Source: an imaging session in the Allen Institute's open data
# One picture holds the inhibitory cells of visual cortex on a plateau

A picture flashed again and again usually loses its grip on visual cortex. In this mouse, seven of eight photographs did so: the inhibitory neurons answered the first flash strongly and then settled down. The eighth looked no more potent on its first flash. But as it repeated, most of the inhibitory cells failed to settle. They stayed on a plateau, even through the blank intervals between flashes, while a minority sank. The plateau was about half as large as the effect of running, and it still appeared after the mouse had given up its task.

A lasting rise shared by hundreds of interneurons is easily taken for arousal. Here a good part of it depended on which picture was being shown.

## The cells and the task

Cortical inhibition comes from several families of neurons. Parvalbumin (PV) cells quickly restrain the cell bodies of excitatory neurons. Somatostatin (SST) cells inhibit dendrites and other interneurons. VIP cells mainly inhibit SST cells, and the interneurons of layer 1 act on the uppermost dendrites. In this eight-month-old male mouse, the calcium indicator jGCaMP8s was targeted to all these families together, so any family name given to a group below is a guess.

The recording followed 814 inhibitory cells for an hour in a 400 µm wide column of primary visual cortex. They lay at eight depths from 35 to 307 µm, nominally layer 1 through layer 2/3. Activity is given as ΔF/F, the fractional rise in a cell's fluorescence, after subtracting most of the glow of the surrounding mesh of axons and dendrites, the neuropil.

The mouse was at the training stage in which natural photographs are introduced, though how often it had seen them is unknown. One picture flashed for 250 ms every 750 ms, with grey in between. After a series of repeats it changed, and a prompt lick earned water. For 37 minutes the mouse worked well, reporting 100 of 127 changes (79%) with a median delay of 0.37 s and licking to 15% of comparable repeats. Then it quit, perhaps sated, and reported only 2 of 126. Another 17 changes came with free water and are not counted. No pupil or eye measurements were available.

## One picture sustains a plateau

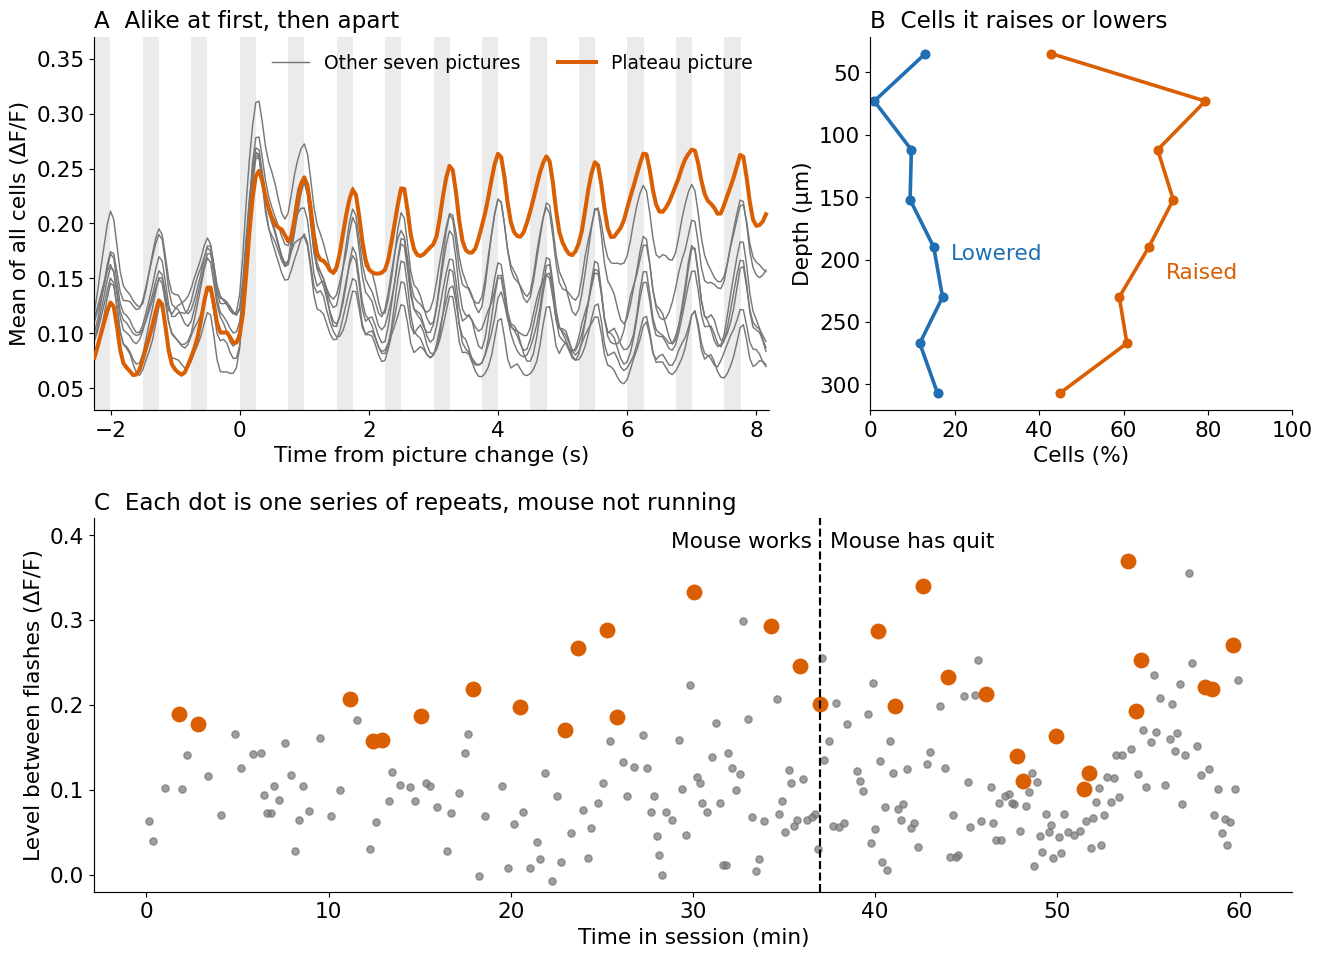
*A: average activity after a change to each picture; grey bars mark flashes. B: share of cells raised or lowered by the plateau picture. C: the level between flashes in each series of repeats, with the plateau picture in orange.*

On its first flash the plateau picture (im062 in the Allen set) raised the population by 0.14 ΔF/F, in the middle of the 0.13 to 0.16 range of the others. Its later flashes evoked about 0.04, as theirs did. What differed was the level between flashes. From the seventh flash onward, the cells stood at 0.22 during the grey intervals, against an average of 0.10 for the other pictures, which ranged from 0.06 to 0.14. That excess of 0.12 is two and a half times the response to an ordinary repeated flash. Shuffling the picture labels 5,000 times never gave any picture more than two-thirds of it. All 32 measurable series of this picture lay above the median of the rest.

The picture reliably raised 62% of the cells above their level under the other pictures, and it was the best of the eight for 53%. Its reach depended on depth: it raised 71% of cells between 73 and 190 µm, but only 43% in the top plane and 45% in the deepest.

The gap opened with a time constant of about 5 s (95% interval 2 to 11 s), largely because activity under the other pictures fell away, from 0.18 after the first flash to 0.10 after the third. Under the plateau picture it dipped from 0.20 to 0.16 and then crept back up. Only about a quarter of the cells reliably climbed after the first few flashes. Once another picture took over, the excess drained with a time constant of 2.6 s (1.6 to 4.3 s).

Running does not explain it. The mouse ran no more during this picture than during the others, and the excess was 0.14 when the wheel had been still for five seconds. It was 0.13 while the mouse worked and 0.11 after it quit. Nor did the cells merely borrow it from the neuropil, since the raised cell bodies brightened, in proportion, nearly three times as much as their surroundings. State may still scale it: during seven nearly motionless minutes late in the session, the excess was only 0.06 over five series. An effect of the picture on pupil or gaze cannot be excluded.

The probable cause is that this picture keeps driving the cells, or stops suppressing them, where other pictures do not. PV and VIP cells are known to grow more responsive over seconds of stimulation, while most SST cells weaken (Heintz et al., 2022). But the widening gap need not mean steadily rising firing. Firing inferred from the calcium signal already showed two-thirds of its eventual excess during the first flash and the interval after it. Much of the slowness could belong to calcium itself.

The plateau had no visible cost to the animal. It detected 12 of 16 changes away from this picture (75%) and 88 of 111 changes away from the others (79%), though so few trials could hide a modest effect.

## A minority moves the other way

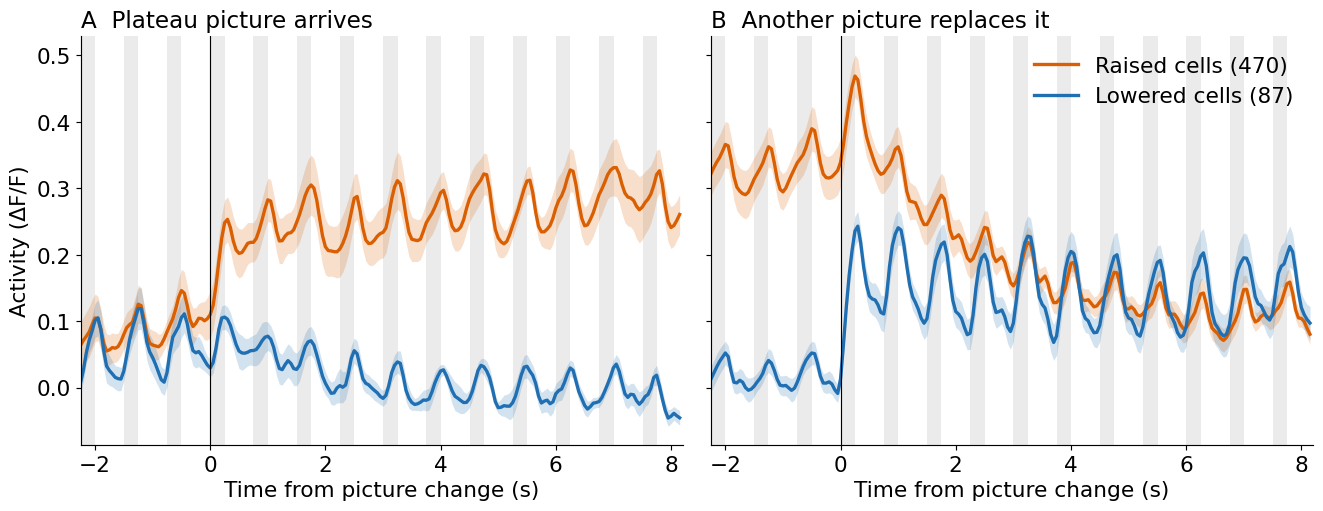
*Cells were grouped by their activity while the mouse worked. The traces come from after it quit (9 changes in A, 14 in B). Bands show standard errors.*

The plateau picture lowered 12% of the cells. They made up roughly 10 to 17% of every plane except the one at 73 µm, where they were almost absent. The division held up over time. Cells classed as raised during the working period later stood at 0.29 under the plateau picture and 0.09 under the others. Cells classed as lowered stood at −0.01 and 0.09.

The lowered cells distinguished the picture within about 0.1 s. They answered its first flash with only 0.06, against 0.18 for other pictures, and they sprang back on the first flash of whatever replaced it. The raised cells gave nearly the same first response to both, 0.14 and 0.13, and separated at about 0.5 s, in the first grey interval. Under the plateau picture they also began to rise again in the last 200 ms of each grey interval, by about 0.02.

This order of events would fit a release from inhibition. SST and VIP cells inhibit each other and have complementary tastes, with SST cells favouring high contrast and VIP cells low contrast (Millman et al., 2020). VIP cells also ramp up between flashes of familiar pictures in this task (Garrett et al., 2020). My guess is that the plateau picture offers little contrast in this part of the visual field. SST cells, and perhaps some PV cells, would fall quiet, and the many interneurons they normally restrain would rise.

The photographs were not available for inspection, and neither group looks like a single family. The raised group is too large to be VIP cells alone. The lowered group reaches into layer 1, where SST cell bodies are rare, and about a fifth of it consists of the fast, PV-like cells described below. And only 62% of the lowered cells dimmed in their uncorrected fluorescence, so for the remainder "lowered" means failing to keep up with a brightening neuropil.

## Each cell keeps its preferences after the mouse quits

The plateau is the largest case of something general: in 93% of the cells, the level between flashes depended on the picture. A cell's profile across the eight pictures during work closely matched its profile after quitting, with a median correlation of 0.86. Random divisions of the session gave 0.88, and profiles of two different cells gave 0.26. Time and loss of motivation together thus added almost no change beyond ordinary variability.

The single favourite picture was less secure. It stayed the same in 63% of cells, compared with 66% across random divisions. Stability did not rest on the plateau picture, because profiles over the other seven still correlated at 0.82.

Together the cells identified the picture almost perfectly. A readout of their grey-interval activity, learned while the mouse worked, named the picture on 99.6% of 1,422 later repeats, where chance is 12.5%. Lingering calcium could carry this information, so it is not evidence of a memory held in spikes. Beyond the shared bias, neighbouring cells were barely more alike than distant ones. The likely basis is that each interneuron draws on its own fixed sample of excitatory inputs, whose balance motivation hardly alters.

## Changes reach the inhibitory cells whether or not the mouse responds

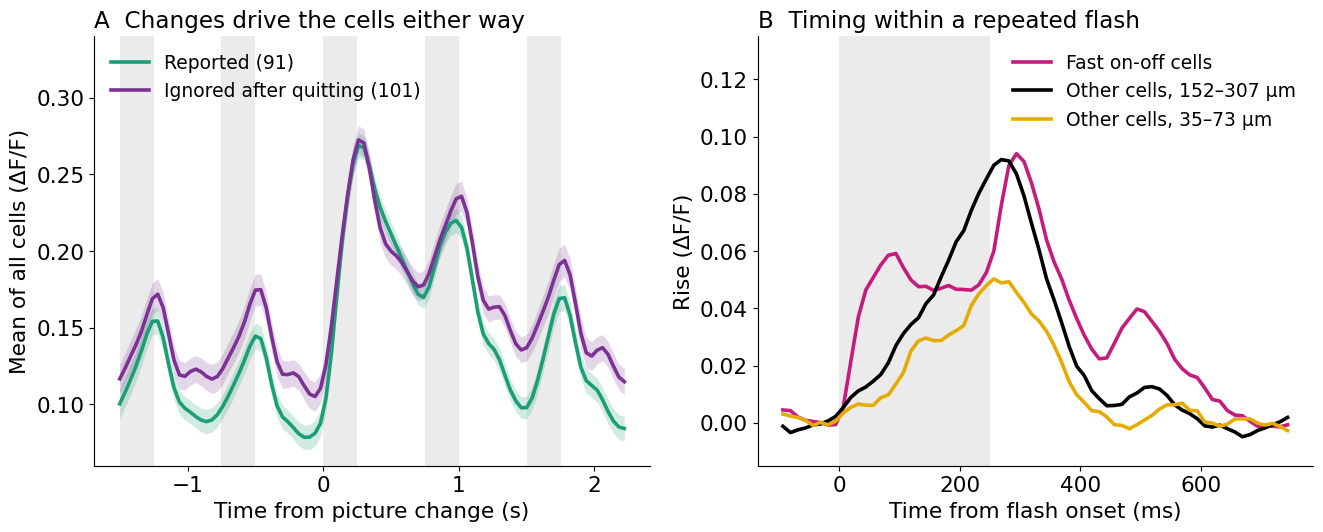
*A: reported and ignored changes, with the mouse not running beforehand. B: the time course of a repeated flash, in flashes other than those used to pick out the fast cells.*

Repeated flashes excited 92% of the cells and suppressed only 3%. The neuropil brightened in the same proportion, however, and subtracting all of its glow makes these shares 77% and 8%. In other work, familiar pictures suppressed VIP cells and novel ones drove them (Garrett et al., 2020). The scarcity of suppression here might therefore reflect leftover glow or an early stage of acquaintance with the pictures.

A change tripled the average response, from 0.047 to 0.149, and 89% of the cells took part. Deep cells responded more to every flash, but the top plane was the most selective for change. There the change response was 4.3 times the repeat response, against about 2.6 times in the two deepest planes.

After the mouse quit, ignored changes still evoked 0.138, compared with 0.167 for reported ones. That is a loss of 17% (95% interval 11 to 24%). The cells reached the same absolute level in both cases, 0.25, and the difference lay in their lower starting point before reported changes. A readout built on reported changes recognised 79% of the ignored ones and mistook 9% of repeats for changes.

The simplest mechanism is adaptation: inputs carrying the old picture have weakened, and a new picture recruits fresh ones. The mouse's failure to lick late in the session probably arose beyond this circuit, which went on announcing the changes.

## A band of fast cells marks both edges of each flash

Most cells brightened gradually during a flash and peaked just after it ended. About 15% (121 cells) jumped at its onset, paused, and jumped again when it went off, with a smaller rebound 250 ms later. They reached half of their first peak about 140 ms before other cells at 152 µm and below reached half of theirs. The recorded times, 30 to 40 ms and about 170 ms after onset, are probably both too early by a few tens of milliseconds.

These cells were concentrated in a band. They made up 27% of the cells from 152 to 230 µm, 3% of those in the top two planes and 8% in the deepest. They formed one end of a continuum, and about 70% of those picked out in half of the flashes qualified again in the other half. The plateau picture drove them least of the eight, with about half the usual response.

Stray screen light is an unlikely source, because it would reverse at the end of the flash instead of producing a second rise. Neuropil subtraction does sharpen the pause between the peaks, but the early jump is present without it. Speed, responses to both edges and scarcity near the surface all suggest PV basket cells receiving strong feedforward excitation. If so, each flash brings a quick pulse of inhibition to layer 2/3 cell bodies, followed by a slower wave from the other interneurons, though slower calcium build-up in those cells could exaggerate the lag.

## Running lifts most cells, and stopping divides them

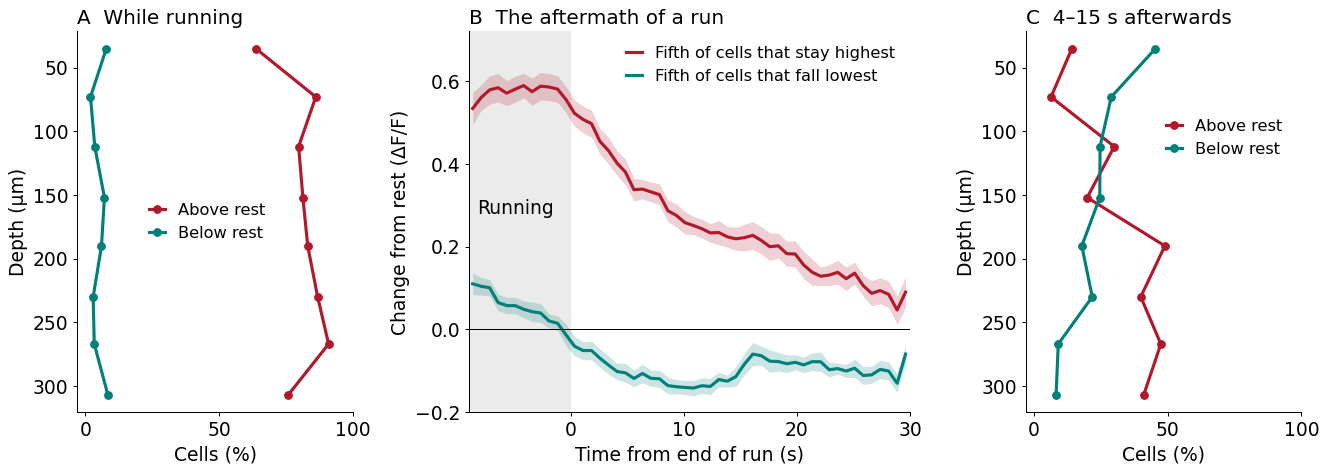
*A and C: share of cells reliably above or below their resting level. B: activity around the end of a run, with cells chosen from the other runs.*

The mouse ran for only 8% of the hour, in 21 bouts that typically lasted 11 s. Running raised 82% of the cells and lowered 5%. The mean rise was 0.23, but individual cells differed widely: the bottom tenth gained nothing and the top tenth gained more than 0.5. Each cell's gain was similar before and after the mouse quit (correlation 0.79). Responses to repeated flashes grew from 0.048 to 0.079, while responses to changes did not grow. Broad recruitment is expected, since running during visual stimulation activates PV, SST and VIP cells alike (Pakan et al., 2016).

Running and the plateau picture recruited the population in different patterns. Their effects correlated at only 0.28 across cells, and running raised more than half of the cells that the picture lowered. This is further evidence that the picture does not simply arouse the animal.

The surprise came after the mouse stopped. From 4 to 15 s later, 32% of the cells remained above rest and 22% lay below it. In the top plane, 45% were below rest and 14% above. At 190 µm and deeper the proportions were reversed, with 14% below and 44% above. Deep cells exceeded the top plane after 19 of 20 bouts. Yet both kinds mingled in every plane, and depth accounted for only about 6% of the variation among cells. The pattern across cells repeated between the early and late parts of the session (correlation 0.89). The most persistent fifth of the cells took about 9 s to lose half their elevation.

Small wheel movements continued after runs, although the pattern held in the still moments between them. Much the same pattern appeared during several minutes of fidgeting on the wheel (correlation 0.84), and roughly its opposite during the motionless stretch (−0.60). It thus looks like a state of restlessness that outlasts running. Acetylcholine fibres in cortex quieten slowly after locomotion, as the pupil narrows (Reimer et al., 2016), and interneuron subtypes differ both in their cholinergic receptors and in the states they favour (Bugeon et al., 2022). A plausible guess is that lingering acetylcholine sustains certain subtypes, commoner at depth, some of which inhibit layer 1.

A small shift of focus with posture could also brighten some cells and dim others. Against this, the shape of a cell's flash response at rest partly predicted its behaviour after a run (correlation 0.45 in held-out cells), which points to cell type. A contribution from focus cannot be excluded.

## Licks come with a wave of their own

The mouse's mistakes separate licking from both reward and picture change. Around 220 unrewarded bouts of licking, 92% of the cells rose above their usual response to the same flash, by 0.07 on average. That is more than a repeated flash itself evokes. The rise began about 0.2 s before the tongue touched the spout and peaked about 0.5 s after. It was 0.06 in the upper four planes and greatest, 0.11, at 267 µm.

The wheel twitched at the same moment, and the neuropil brightened in similar proportion to the cell bodies. The wave is therefore probably a widespread input tied to movement or alerting, with nothing to show that it is specific to the tongue or to a decision. It may account for some of the extra response to reported changes.

High inhibitory activity beforehand went with failure. While the mouse worked, it reported 88% of the changes that arrived when the population was in its lowest third, and 67% of those in its highest third. After allowing for running, time in the session, recent licking and the one picture the mouse often missed, the link held for activity just before the change (p about 0.01) but not for the preceding three seconds as a whole. Since the plateau picture raised the same population without evident harm, the better guess is that a restless mouse both excites its interneurons and misses changes.

## What this column shows

In this one patch of one mouse, inhibitory cells followed the edges of a flash within a tenth of a second, the identity of a picture over seconds, and the aftermath of movement over tens of seconds. Picture and movement both shifted the sustained level of most cells, in largely different patterns, while giving up the task changed the visual responses little. Which picture sustains a plateau probably depends on what falls in this column's part of the visual field, and a neighbouring column might well favour another.

